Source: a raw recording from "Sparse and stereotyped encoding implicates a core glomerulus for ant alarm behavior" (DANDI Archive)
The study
The authors image odour-evoked calcium responses in living clonal raider ants (Ooceraea biroi) given alarm pheromones, general odorants or paraffin oil (negative control). They ask how alarm pheromones are represented across glomeruli and how alike this is between individuals.

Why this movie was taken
It is one of many recordings, from the general odorant set; nobody chose it for what it shows. A 60-day-old clonal line B worker (ie1-DsRed, ObirOrco-QF2, 15xQUAS-GCaMP6s) receives 48% propionic acid from 2.3 to 7.3 s. GCaMP6s in olfactory sensory neuron axons brightens as calcium rises. Right antennal lobe; stated up lateral, right anterior, but the picture may be rotated or mirrored. Left panel: fluorescence, dim planes brightened. Right panel: largest dF/F among planes against the first two volumes, black 0% or less to white +160%; falls are not shown, and movement or depth drift can cause speckle, patches or bright edges. Maximum projection of 8 of 33 planes (35-140 µm deep), so depth is lost; sideways movement corrected per plane. 40 volumes, about 1.2 s apart, 0-47.18 s; 0.385 µm per pixel.

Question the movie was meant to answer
Does calcium in the antennal lobe change with propionic acid and, if so, where, when and for how long?

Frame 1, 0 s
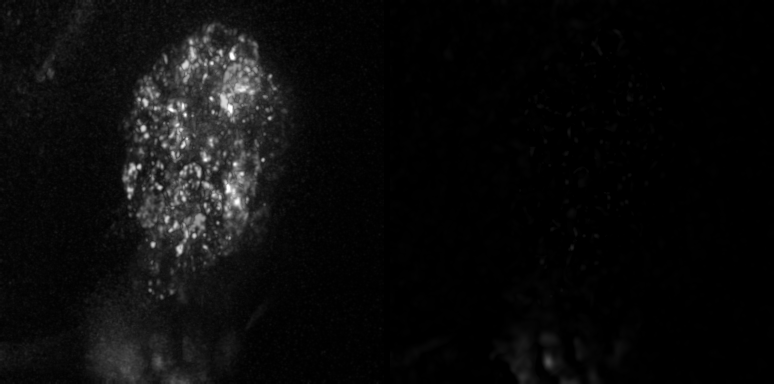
This is the right antennal lobe of a living clonal raider ant, the first brain station for smell. Olfactory sensory neurons in the antenna send their axons here, and in insects generally, axons of neurons sharing a receptor converge on the same glomerulus, where they contact projection neurons and local interneurons. An odour that opens the receptor channels makes these neurons fire, and calcium enters their terminals to drive transmitter release; GCaMP6s reports that calcium. Only Orco-expressing neurons carry the sensor, which matters because acids in other insects are often detected by ionotropic receptors that do not need Orco. Propionic acid may therefore recruit few of the labelled axons, although the high dose could engage odorant receptors too.

The lobe is now at rest, before odour. Its axons already glow in a dense oval of bright puncta and clumps, probably terminals and varicosities within many overlapping glomeruli, showing sensor abundance and resting calcium rather than a response. The change map is almost empty across the lobe, as expected for a volume that helps define the baseline. The stronger patches in the diffuse tissue beyond the lobe's end are banded and precede the odour, so they probably reflect tissue movement rather than olfactory activity.

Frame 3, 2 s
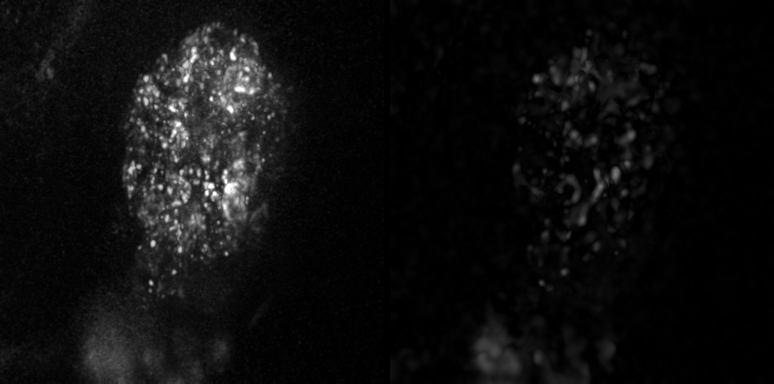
The lobe shows its first departure from baseline as the odour valve opens, but this looks more like shifting tissue than a glomerular response. With volumes about 1.2 s apart, this third volume falls at about 2.4 s, barely after the 2.3 s onset, leaving little time for odour to reach the antenna, receptors to open and GCaMP6s to brighten.

The weak increases are scattered through most of the lobe as spots, arcs and short strips, rather than filling one or a few rounded glomeruli. Labelled axons also change their pattern of puncta while the lobe's outline stays put, and unlabelled-looking tissue beyond its end changes too. Together these suggest a slight depth shift, perhaps from body or muscle movement, bringing different terminals into the imaged planes. The first two volumes define the baseline, so their near-emptiness says little about normal fluctuation. Early calcium entry in some axons cannot be excluded; a true response should persist in compact glomerular territories.

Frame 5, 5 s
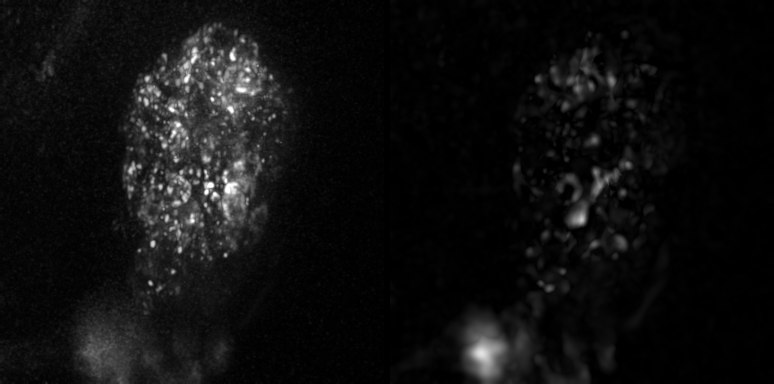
Axons in one compact region of the lobe's half nearer the diffuse tissue brighten while the valve is open, but too early and in too much company for a secure odour response. A filled patch about 11 by 7 µm strengthens sharply between about 2.4 and 3.6 s and holds at 4.8 s, which could suit a glomerulus, or part of one, whose receptor neurons fire together. Yet the neighbouring arc and strip and broad clusters in the opposite half strengthen in the same 3.6 s volume, and labelled puncta keep rearranging under them, as if another section of the same terminals were being imaged.

Other recordings favour that reading. In another propionic acid trial of this ant, the same arc and strip flash up at 2.4 to 3.6 s and fade by 4.8 s, while a disc-shaped glomerulus moves in and out of view. Clear odour-driven rises in this dataset begin at about 6 s or later, so the air probably takes seconds to reach the antenna. This patch is therefore probably a depth shift, although very early calcium entry cannot be excluded. The tissue beyond the lobe fades as the patch rises, then brightens strongly at 4.8 s, probably from its own movement.

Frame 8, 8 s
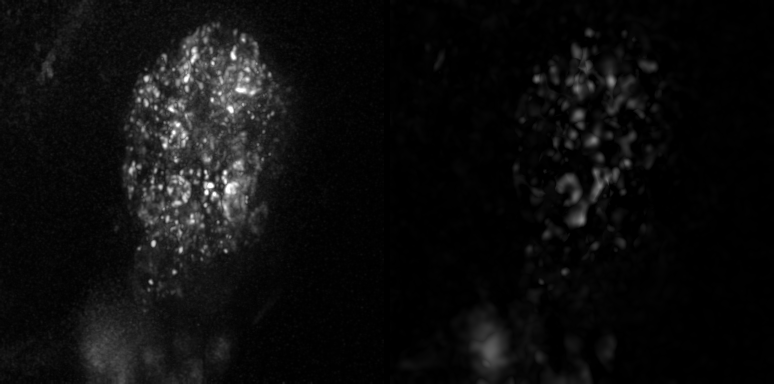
The early patch behaves even less like a calcium response, because its axons dim and recover while the valve is still open. It weakens sharply at about 6.0 s, is bright again by 7.3 s, then slips slightly at 8.5 s. Scattered spots toward that end of the lobe fade and return with it, just as the tissue beyond peaks. GCaMP6s reports slow changes, so a shared brief depth shift explains this better than many axons pausing together; one movement can brighten one structure and dim another at a different depth.

The neighbouring arc and strip persist through that disturbance, and the arc thickens modestly. The arc could be the rim of a glomerulus, since in honeybees many sensory axons branch mainly in the outer region (PMC4148592). Sustained calcium there is possible, but a lasting depth offset is likelier because the arc appeared with the shift at valve opening. No territory yet shows a clear, steady rise of its own. Only one volume follows valve closure, and with the delays seen in other recordings an odour response could still be about to start.

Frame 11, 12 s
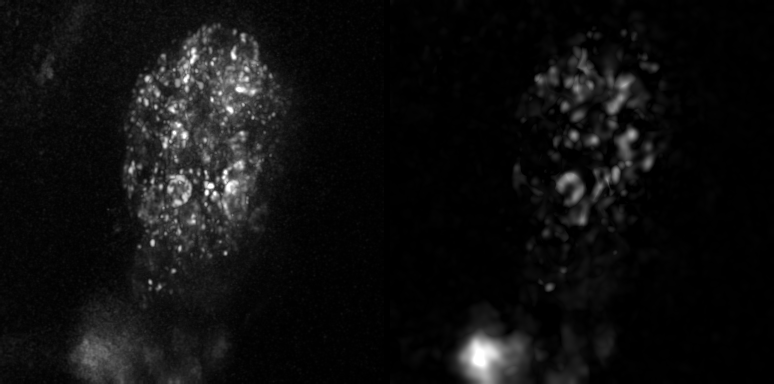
Axons in the lobe's opposite half now begin a steady local rise, the first change here that looks like an answer to propionic acid. An elongated territory stands out from its surroundings by about 9.7 s and climbs without a break to roughly +50% at 12.1 s, when it measures about 18 by 10 µm, the size of one elongated glomerulus or two neighbours. It keeps rising at 10.9 s while the early patch drops sharply, so it does not share that patch's movement. The start comes about 7 s after valve opening, yet in another trial of this ant the same place brightens from 7.3 s with this odour, and two other ants show a single strong territory in this half from 8.5 to 9.7 s. Receptor neurons tuned to the acid are therefore probably firing here, though drift may add to the size of the rise.

The early patch stays erratic, bright at 9.7 s and only partly recovered at 12.1 s. The arc becomes a nearly closed ring about 13 µm across, matched by labelled terminals around a dim core, while other puncta nearby dim; slow depth drift is probably the better explanation there. Patches along one side jump at 12.1 s together with a flare beyond the lobe, suggesting movement.

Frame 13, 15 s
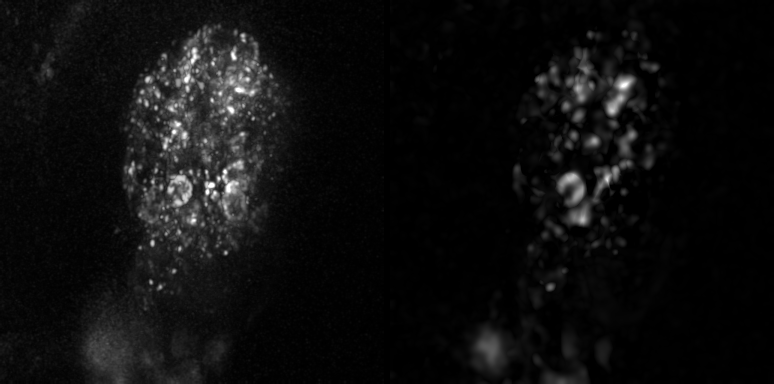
The axons of the elongated territory keep gaining calcium signal about 7 s after the valve closed, as a delayed propionic acid response should. Between 12.1 and 14.5 s it rises from about +50% to +80%, smoothly and ahead of its surroundings, and a hooked row of bright terminals begins to stand out within it. In other recordings of this dataset, odour-driven rises likewise climb for several seconds after closure and then fade slowly, so the lack of an odour-off decline is no argument against it. Lingering acid or slow sensor recovery could both prolong the signal.

The ring also thickens around its dim core, and the early patch beside it recovers and broadens. Slow depth drift remains the better explanation for these, because they began with the shift at valve opening. Elsewhere a second group of terminals takes on a clearer oval outline while the change map stays mostly dark there, as if a different section of that glomerulus is being imaged rather than its axons being activated.

The flare beyond the lobe collapses by 13.3 s and the elongated territory continues without it, so that brief movement is not its cause.

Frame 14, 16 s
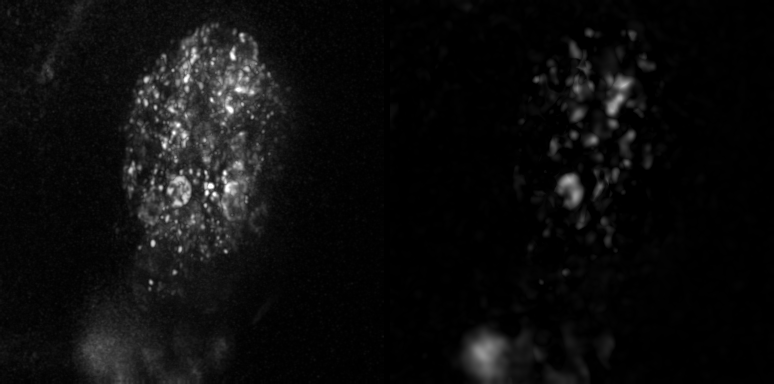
The whole lobe steps through the imaged depth between about 14.5 and 15.7 s, which separates moving tissue from the likelier odour response. The early patch collapses to a faint remnant, the strip beside the ring and scattered spots in the opposite half lose about half their rise, and the elongated territory slips only from about +80% to +60%. This is the patch's third abrupt dip, after those at about 6.0 and 10.9 s. That spacing hints at a recurring body or gut movement, though three dips are few. Losing most of a rise within one volume is fast for GCaMP6s, and its rebounds came without any new odour pulse, so the early patch is probably not a calcium response.

The ring's dim core fills in during the same volume as labelled terminals occupy more of its interior. A section shifting toward the glomerulus's terminal-rich cap would do this, whereas calcium entry alone should brighten the same terminals. The tissue beyond the lobe brightens again. The elongated territory stays well above its surroundings, so the axons there probably remain active, with the movement merely trimming their apparent brightness.

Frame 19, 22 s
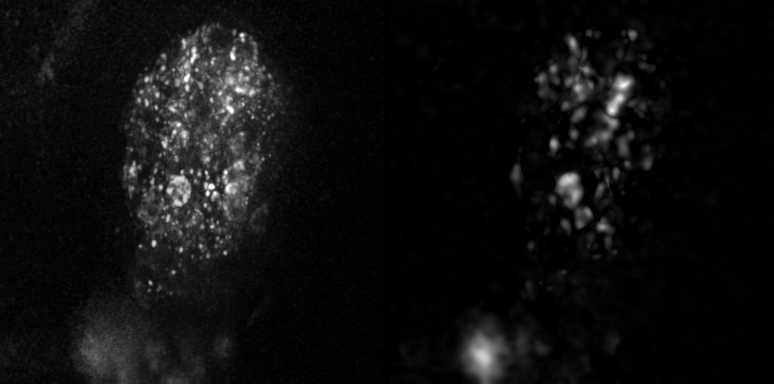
The elongated territory's axons regain their earlier level and hold near +70 to +80% from about 17 to 22 s, 10 to 14 s after the valve closed. In other ants given propionic acid, the matching territory is also still high at this stage, so a slow decay is expected and the absence of an odour-off drop is not surprising.

Neighbouring changes look more like section. The ring's labelled terminals close over most of its dim core by about 18 s, then hold as a nearly filled disc. This fits a section drifting into the glomerulus's terminal-rich cap and staying there: in another trial of this ant the same disc appears and disappears as the tissue shifts, with little calcium rise.

The patch touching it, apparently the early one, regrows between about 17 and 21 s and holds. Its earlier dips were roughly 5 s apart, but none appears near 20.6 s, so the regular body rhythm I suggested at 16 s is weakened. The tissue beyond flares at 18.2 s, nearly vanishes at 19.4 s and returns at 21.8 s without matching swings in the disc, so its fast movement probably does not drive the slow gains.

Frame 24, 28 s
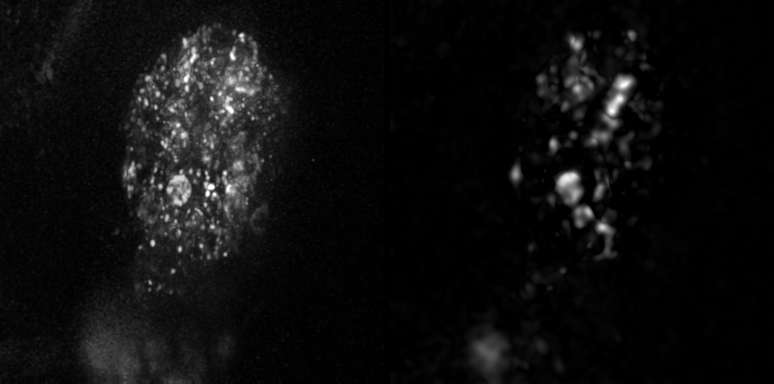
The elongated territory's axons stay elevated about 20 s after the valve closed, between roughly +65 and +100%, with no downward trend. That is long for a five-second pulse, but odour-driven rises in other recordings of this dataset also outlast the pulse by tens of seconds, so a true response can persist; drift may be hiding a slow decline. The filled disc stays strong and its labelled terminals keep the same outline, while the patch touching it strengthens without another abrupt dip, further weakening the idea of a regular body rhythm. For these a lasting depth offset remains simpler.

A narrow clump of terminals at the lobe's flank strengthens in one step at about 23 s and then holds. It lies on the boundary between labelled and dark tissue, where a small displacement would produce a large apparent rise, so movement is more likely than calcium entry so late.

A narrow, branched strip beyond the patch lengthens gradually from about 23 to 28 s to roughly 14 µm. Its shape suggests a glomerular border or short axon bundle entering the imaged depth, although that identity is a guess. Scattered spots in the opposite half weaken modestly. The tissue beyond the lobe dims at 25 s without taking the disc with it.

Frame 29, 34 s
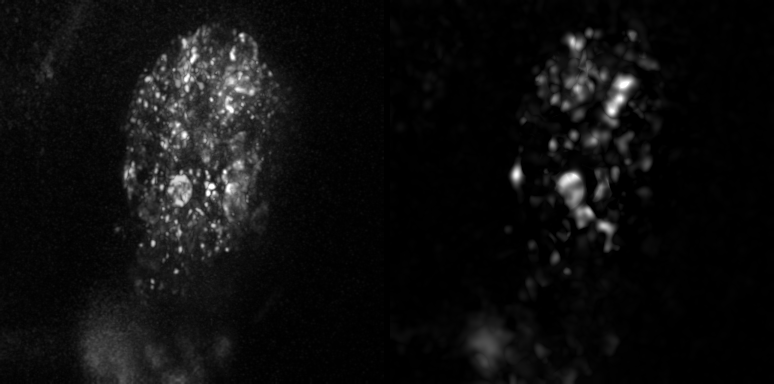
The elongated territory's axons hold near +95% almost 27 s after the valve closed, so its probable odour response has neither faded nor been followed by a new one. The remaining changes in the lobe look like one small shift in tissue position that then persists. At about 30 s the flank clump, already raised since about 23 s, takes a second step up and stays strong. At about the same time the filled disc's increase stretches toward the patch touching it, while the branched strip beyond shortens and weakens for a few volumes. Gains and losses arriving together in neighbouring structures suggest that the imaged section moved slightly. The clump's place at the edge of the labelled tissue makes it especially sensitive to such a shift, though spontaneous calcium entry there remains possible.

The disc otherwise holds its plateau. The tissue beyond the lobe fades sharply at 31 s and returns by 33 s without moving either the disc or the elongated territory, again pointing to separate motion.

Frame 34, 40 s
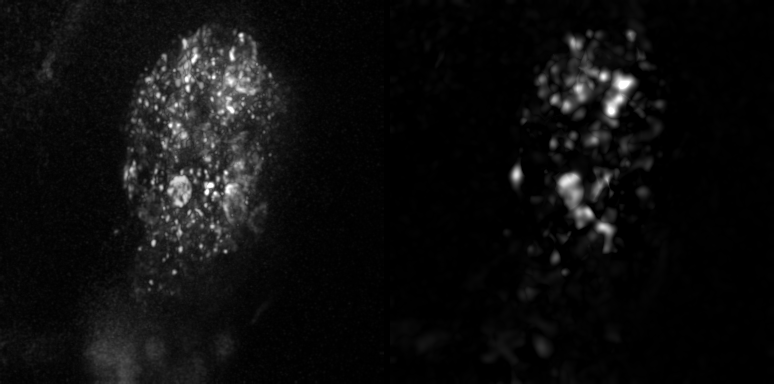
The lobe's labelled axons hold their plateau almost 33 s after the valve closed. The elongated territory stays near +100%; odour-driven rises in other recordings are still partly up this late, though most have declined, so its flat course is probably a slowly fading response combined with a lasting offset in tissue position. The disc and the patch touching it barely change, the flank clump varies a little, and the branched strip recovers, so the weakening I noted around 30 s did not continue. For these structures, which do not share the elongated territory's onset, a lasting offset explains the persistence more simply than prolonged firing.

Scattered spots among the terminals in the opposite half strengthen slightly. A faint oval outline of terminals near one flank also sharpens by 40 s with little matching rise, more like a section change than activation.

The tissue beyond the lobe builds to a flare at about 38 s and loses most of it within one volume, without a matching drop in the disc. This again separates its rapid movement from the lobe's steady pattern.

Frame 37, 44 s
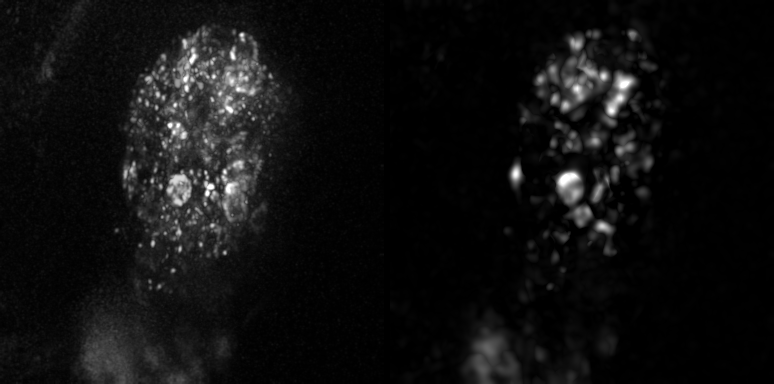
The lobe's labelled axons move further from baseline more than 36 s after the valve closed, which a five-second odour pulse does not readily explain. The filled disc strengthens modestly, most along the edge facing the opposite half, while the patch touching it barely changes and the branched strip weakens slightly.

In that opposite half, the increase spreads between the scattered spots until they form a loose mesh, and fainter patches along the flank opposite the bright clump appear by 41 s and persist. Many glomerular territories gaining weakly together, with no new odour, is what continuing depth drift would produce. A slow rise in resting calcium or spontaneous firing across many axons is also possible, so the plateau I described at 40 s was not quite stable.

The tissue beyond the lobe flares again by 42 to 44 s. The lobe's flank gain began before that peak, and the earlier flares left the disc unmoved, so a direct link is unlikely.

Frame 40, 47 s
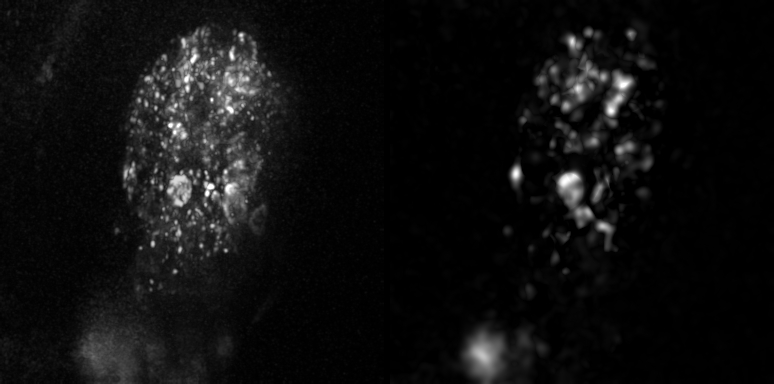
The lobe ends the recording with its labelled axons still displaced from baseline, almost 40 s after the valve closed. The elongated territory has stayed near +90 to +100%, so the end of its response was not captured. The disc and flank clump hold apart from small fluctuations. The loose mesh in the opposite half thins slightly by 46 to 47 s, so the broad gain I described at 44 s did not continue.

As it thins, the disc's increase reaches further toward the patch touching it, and a faint oval outline of terminals beside the lobe's flank sharpens with little matching rise. Together these suggest another small shift in section. The tissue beyond almost vanishes at 46 s and flares at 47 s without moving the disc.

Over the whole movie, the elongated territory is the probable propionic acid response: it rises steadily from about 9.7 s, at a place that answers this odour in another trial of the same ant, and not clearly to 3-hexanone. The early patch, ring and flank clump are better explained by movement. Other weak responses could be hidden, and acid-sensing neurons lacking Orco would be unlabelled.

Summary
Olfactory sensory neurons carry odour signals from the ant's antenna into the antennal lobe, where their axons end in glomeruli; GCaMP6s reports calcium in the Orco-expressing ones. At rest (0 s) the labelled terminals already glowed, reflecting sensor abundance and resting calcium. Scattered increases at about 2.4 s and a compact patch at 3.6 s came too soon after valve opening, across too many structures, for a secure odour response; the patch then dipped near 6.0, 10.9 and 15.7 s and rebounded. An elongated territory in the opposite half behaved differently. It rose steadily from about 9.7 s, reached about +80% by 14.5 s and stayed near +90 to +100% late in the recording, probably because receptor neurons there answered propionic acid. Beside the early patch, an arc became a ring and, by about 18 s, a nearly filled disc that persisted. A flank clump stepped up at about 23 and 30 s. Those structures changed shape or position while other terminals dimmed, so lasting depth drift with brief movements probably explains them. Tissue beyond the lobe flickered separately.

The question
Probably yes, in one place. The elongated territory in the half of the lobe away from the diffuse tissue, about 19 by 7 µm, separates from its surroundings at about 9.7 s, some 7 s after nominal valve opening and just after closure, climbs until at least 14.5 s and is still raised at 47 s (compare 8, 12, 15 and 47 s). The delay fits other recordings of this dataset, where clear odour-driven rises start between about 6 and 10 s. Another trial of this ant shows the same place responding to propionic acid from 7.3 s but without a clear local rise to 3-hexanone, and two other ants show one strong territory in a similar place. An odour-driven glomerulus has also been reported in this line with propionic acid (PMC11265976), though whether it is this one is unknown. Duration exceeds 37 s here, but drift probably inflates the size and hides any decline. The patch at 3.6-4.8 s, the ring and the flank clump cannot be attributed to odour. No paraffin oil trial was compared, and acid-sensing neurons lacking Orco are unlabelled.

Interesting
First, the probable response is sparse and slow, with one main territory that far outlasts a five-second pulse. Acid retained at the antenna, prolonged firing or slow sensor recovery could each do this. I am moderately confident in the response and unsure of the cause of its length; paraffin oil trials, a measured odour arrival time and a calcium-insensitive reference in the same axons would test both.

Second, one glomerulus-sized territory shows labelled terminals around a dim core at 8 s and a nearly filled disc by 34 s. In another trial of this ant the same disc comes and goes as the tissue shifts. Its sensory axons may occupy a rim and cap, leaving the core to other neurons, as honeybee sensory axons favour the outer region (PMC4148592). I am moderately confident; a high-resolution stack with synaptic and projection-neuron labels would test this.

Third, tissue beyond the lobe flares and fades repeatedly, sometimes within one volume, usually without moving the disc. Muscle, gut or haemolymph movement could do this locally, though its identity is a guess. I am fairly sure it is separate from the lobe's slow changes; faster single-plane imaging alongside video of body movements could identify its source.

